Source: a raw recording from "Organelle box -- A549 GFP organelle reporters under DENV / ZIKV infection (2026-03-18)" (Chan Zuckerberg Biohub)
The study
Live A549 human lung adenocarcinoma cells, each well carrying one GFP-tagged organelle marker, are imaged in 3D every 6 hours on a spinning-disk confocal. Wells are uninfected (two replicate wells), Dengue-virus-infected or Zika-virus-infected.

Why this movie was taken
It is one field of uninfected control well B4, one of 17 uninfected fields with this marker, for comparison with 9 Dengue (C4) and 9 Zika (D4) fields. It was not chosen for what it shows and may be uneventful. Two grey panels show the same field. Left: GFP-tagged ATG101, a marker for autophagosome formation sites, as a maximum projection that may not span the cells' whole depth (gamma 0.7, fixed contrast, reduced in size; the brightest parts can saturate). Right: label-free phase reconstructed from brightfield, one plane. Scale 0.353 µm per pixel. Only 4 frames, at 0, 6, 12 and 18 h after the first frame, so cells can move, divide or detach unseen between frames. Filming began a few hours after virus was added to the infected wells. Bleaching, drift and focus are not corrected. There is no separate nuclear, membrane or infection channel.

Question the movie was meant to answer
Without virus, how are the ATG101 signal and the cells' number, shape and position arranged, and do they change over 18 h?

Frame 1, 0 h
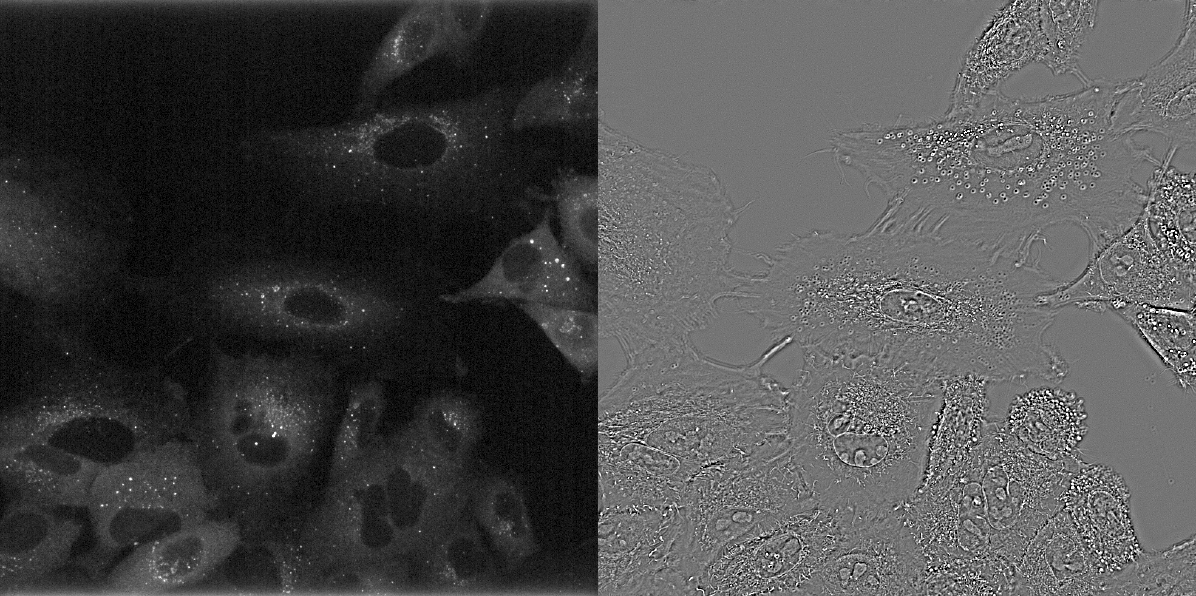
These A549 cells carry GFP-tagged ATG101, a subunit of the ULK1 complex together with ULK1, FIP200 and ATG13. From other work, ATG101 stabilises ATG13 and helps recruit downstream machinery, so when nutrients fall or cargo needs clearing, the complex gathers from the cytosol at sites on or near the ER where a phagophore begins. It usually leaves within minutes, so frames 6 h apart sample the population of sites, never the life of one site. These uninfected cells set the baseline against which virus-driven change will be judged.

At the start the cells look attached and healthy, with no clear sign of division or death. They leave open substrate: some spread into broad, thin sheets with ruffled or fibrous edges, while smaller cells pack together in the lower field. ATG101 is mostly a diffuse cytoplasmic pool that leaves the nuclei dark, plus scattered puncta, often near the nucleus, consistent with basal autophagy initiation. Some puncta could instead be tag aggregates or autofluorescent lysosomes, and their number does not measure autophagic flux. Cells differ: a tapered cell at the right has a few large, bright puncta, whereas the spread cells carry many finer ones, their cytosol dimmer probably because they are thin. The upper spread cell is also full of round vesicles in phase, perhaps lipid droplets or vacuoles, most without matching ATG101 signal.

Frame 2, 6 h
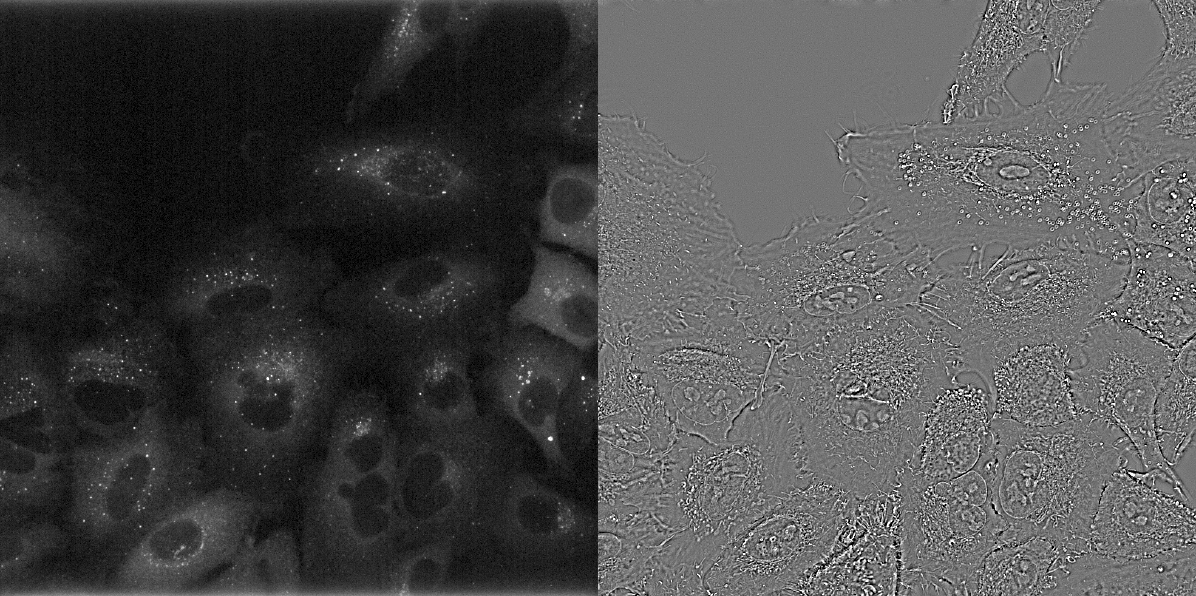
The cells have moved and spread into free space, as expected of an uninfected culture that is still growing and migrating. Open substrate falls from about 28% to 18% of the field: the gaps beside the middle spread cell and between the lower group and the right-hand cells have largely closed, although the largest open area remains. Where one spread cell lay, two flattened cells now sit side by side. They may be daughters that rounded up, divided and re-spread between frames, since no neighbour is an obvious source. Their nuclei, however, are about as large as the earlier cell's (roughly 150 to 190 µm² against 180 µm²), so division is not secure and a neighbour could have migrated in. No cell is visibly in mitosis or dying.

ATG101 remains a diffuse cytoplasmic pool with puncta, arguing against a large shift in autophagy initiation. Within cells its arrangement varies: in the upper spread cell puncta now crowd toward one side of the nucleus and also overlie it, probably in cytoplasm above or below. That cell keeps its vesicles but they have scattered, many now lying toward its border with the right-hand cells. They look smaller, but their phase contrast has switched from dark-centred rings to bright-centred spots, so a changed focal plane is enough to explain it. Large bright puncta now mark a cell farther down the right side, possibly the tapered cell relocated, so such puncta may be a lasting trait of some cells.

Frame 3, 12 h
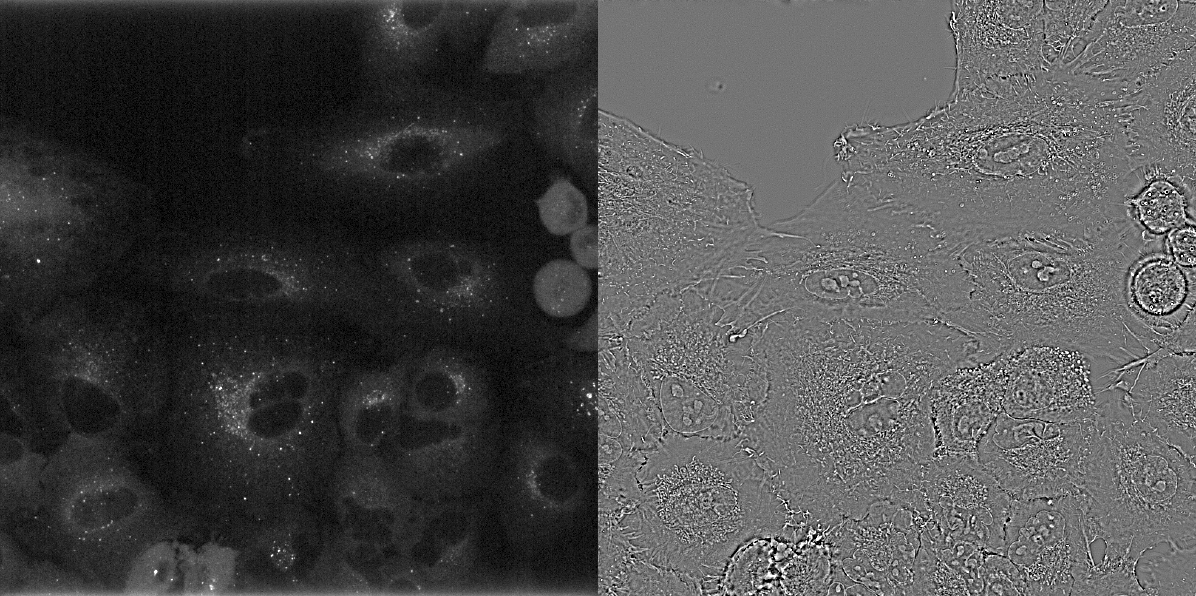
Several cells have let go of their flat shape, most probably to divide. The clearest is at the bottom: a cleft with bleb-like membrane separates two strongly labelled halves, and each half holds a dim, nucleus-like patch. This looks like late cytokinesis with nuclei re-forming, although no DNA marker proves it and a dying, blebbing cell is not fully excluded. At the right edge, where two strongly labelled cells lay spread at 6 h, three rounded cells now sit. The largest is a smooth sphere about 20 µm across with ATG101 nearly even to its centre, as after nuclear envelope breakdown. The two smaller ones each have an off-centre dim patch that could be a nucleus, so they may be a recently divided pair. Detachment could also round them, and a thick cell projected through its depth can hide its nucleus.

The rounded cells show about half as many detectable puncta per area as the strongly labelled cells there at 6 h. Their cytosol is no brighter, so glare alone does not hide puncta, but depth outside the projection might. Elsewhere, ATG101 stays in perinuclear clusters of fine puncta, so basal initiation probably continues. In the upper spread cell puncta now rim the nucleus, and the phase vesicles are fewer and fainter than at 6 h under similar contrast, with small ones lingering toward the right-hand cells. That favours real loss, perhaps lipid use, though focus could contribute. In the lower group a compact cell lies against or over a neighbour whose nucleus is flattened beside it, from overlap or early cell-in-cell contact. Cells continue to spread, leaving about 14% of the substrate open.

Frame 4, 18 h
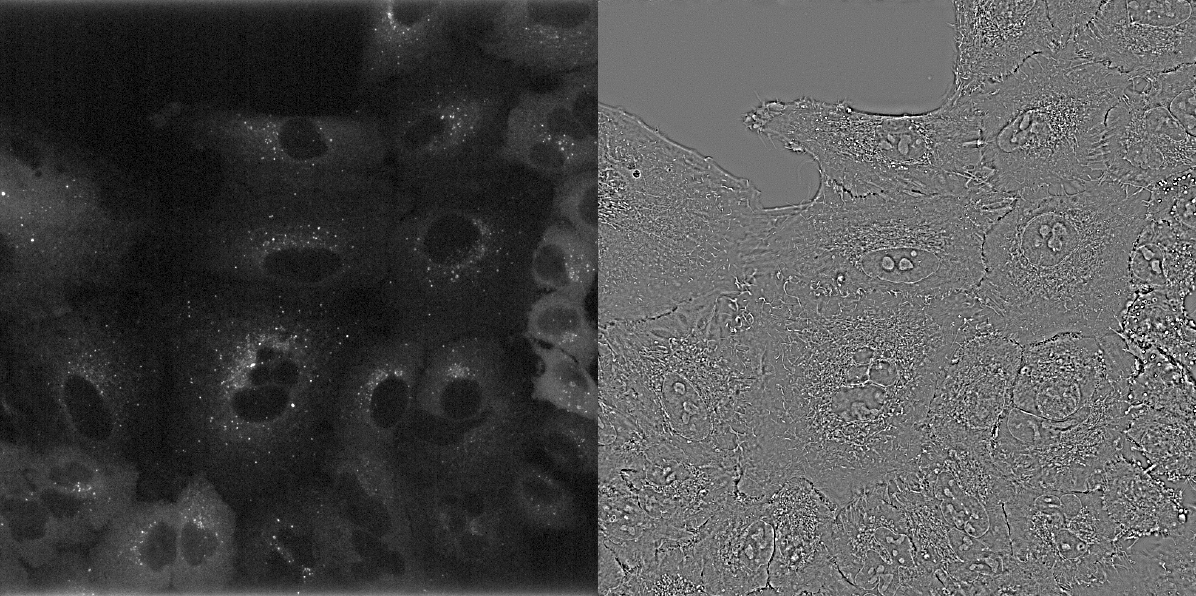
The culture has kept dividing, and cells that had rounded by 12 h have apparently spread again. At the bottom, the cleft cell has become two adjoining cells, each with a clear nucleus and perinuclear puncta, as expected once cytokinesis is complete; death there is now unlikely. At the right edge, compact attached cells with dark nuclei and puncta replace the rounded ones. Two of those nuclei are about 110 µm², smaller than those of the strongly labelled cells there at 6 h, so mitosis best explains that rounding too. The upper spread cell also probably divided, as two cells with nuclei of roughly 120 and 150 µm², against about 190 µm² at 12 h, now meet there, although a neighbour could have moved in. The tip at their leading edge lies about 35 µm farther into the open substrate, which is down to about 12% of the field.

Detectable puncta in the strongly labelled right-edge cells return to near their 6 h density, consistent with initiation resuming after mitosis. Other work finds ATG13 and WIPI2 puncta repressed in mitosis and attributes this to CDK1 (PMC7138195), whereas another study finds ULK1 and ATG13 diffuse in mitotic HeLa cells yet argues that CDK1 promotes mitotic autophagy (PMC7282624). Thick rounded cells could still have hidden puncta. The right-edge and bottom cells were already brighter than the thin sheets at 0 and 6 h, so compact shape or higher expression, rather than recent rounding alone, probably explains their bright cytosol. Elsewhere, including the central cell with several nuclear lobes or nuclei, perinuclear clusters persist. In the lower group a neighbour's nucleus now curves round a compact cell, so overlap or cell-in-cell contact remains possible. This uninfected field shows growth without a field-wide shift in ATG101.

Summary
ATG101 belongs to the ULK1 complex, which other work shows gathers briefly on or near the ER to start autophagosomes. In these uninfected A549 cells it stays mainly a diffuse cytoplasmic pool, excluded from nuclei, with puncta often clustered beside the nucleus. This fits basal initiation, although some puncta could be tag aggregates or autofluorescent lysosomes.

At 0 h the cells range from broad thin sheets to compact neighbours, with open substrate between them. By 6 h they have spread and closed several gaps, and two flattened cells lie where one had been, from division or migration. At 12 h three cells at the right edge are rounded and mostly evenly labelled, and a cell at the bottom is cleft into two halves, probably in late cytokinesis. By 18 h attached cells with clear nuclei and perinuclear puncta occupy both places, so mitosis explains the rounding better than death. The upper spread cell loses most of its phase vesicles by 12 h and has probably divided by 18 h. Cells keep spreading, but some substrate remains open.

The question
The movie answers this partly. All four frames show ATG101 as diffuse cytoplasm plus mostly perinuclear puncta, with marked differences between cells and no field-wide shift over 18 h: clear puncta number about 9, 9, 8 and 9 per 1000 µm² of covered area. Open substrate falls from about 28% to 18, 14 and 12%. Cell number appears to rise, best supported by the cleft cell at 12 h that becomes two cells at 18 h, though migration into the field contributes and cells were not counted. The pair at 6 h is weaker evidence, because its nuclei are no smaller than the earlier cell's. Cells flatten and close gaps (0 to 6 h), some round (12 h), and rounded cells apparently re-spread (18 h). Six-hour gaps leave identities and most divisions inferred, and puncta report neither site lifetime nor autophagic flux. Uncorrected bleaching and focus mean small changes in puncta could be missed, and one field cannot represent the well.

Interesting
First, the central cell keeps several nuclear lobes or nuclei from 0 to 18 h without visibly dividing, and its puncta crowd around them, most conspicuously at 12 and 18 h. It is not unique: lower neighbours here and cells in other uninfected fields also have lobed or multiple nuclei, so this looks like a feature of the culture. It may be polyploid, after failed cytokinesis or fusion. I am confident of the persistence, much less of the cause. A DNA stain, a membrane marker and 3D puncta counts per cell volume would test it. A neighbouring nucleus that is flattened at 12 h and curved round a compact cell at 18 h could be overlap or cell-in-cell contact, where a crescent host nucleus is typical (PMC7563411); the same membrane marker in 3D would tell.

Second, detectable puncta per area in the strongly labelled right-edge cells halve when they are rounded at 12 h and recover by 18 h. Initiation may pause in mitosis, as reported for ATG13 and WIPI2 puncta (PMC7138195), but thickness could hide puncta; confidence is low to moderate. Imaging every few minutes with a chromatin marker and FIP200 or WIPI2 would separate these.

Third, the upper cell's vesicles fade and thin out before its probable division. If they are lipid droplets, the cell may be consuming stores. Focus differs between 0 and 6 h, so the loss rests mainly on 6 to 12 h; confidence in it is moderate, in its meaning low. BODIPY imaging through focus, with lipase or autophagy inhibitors, would test it.

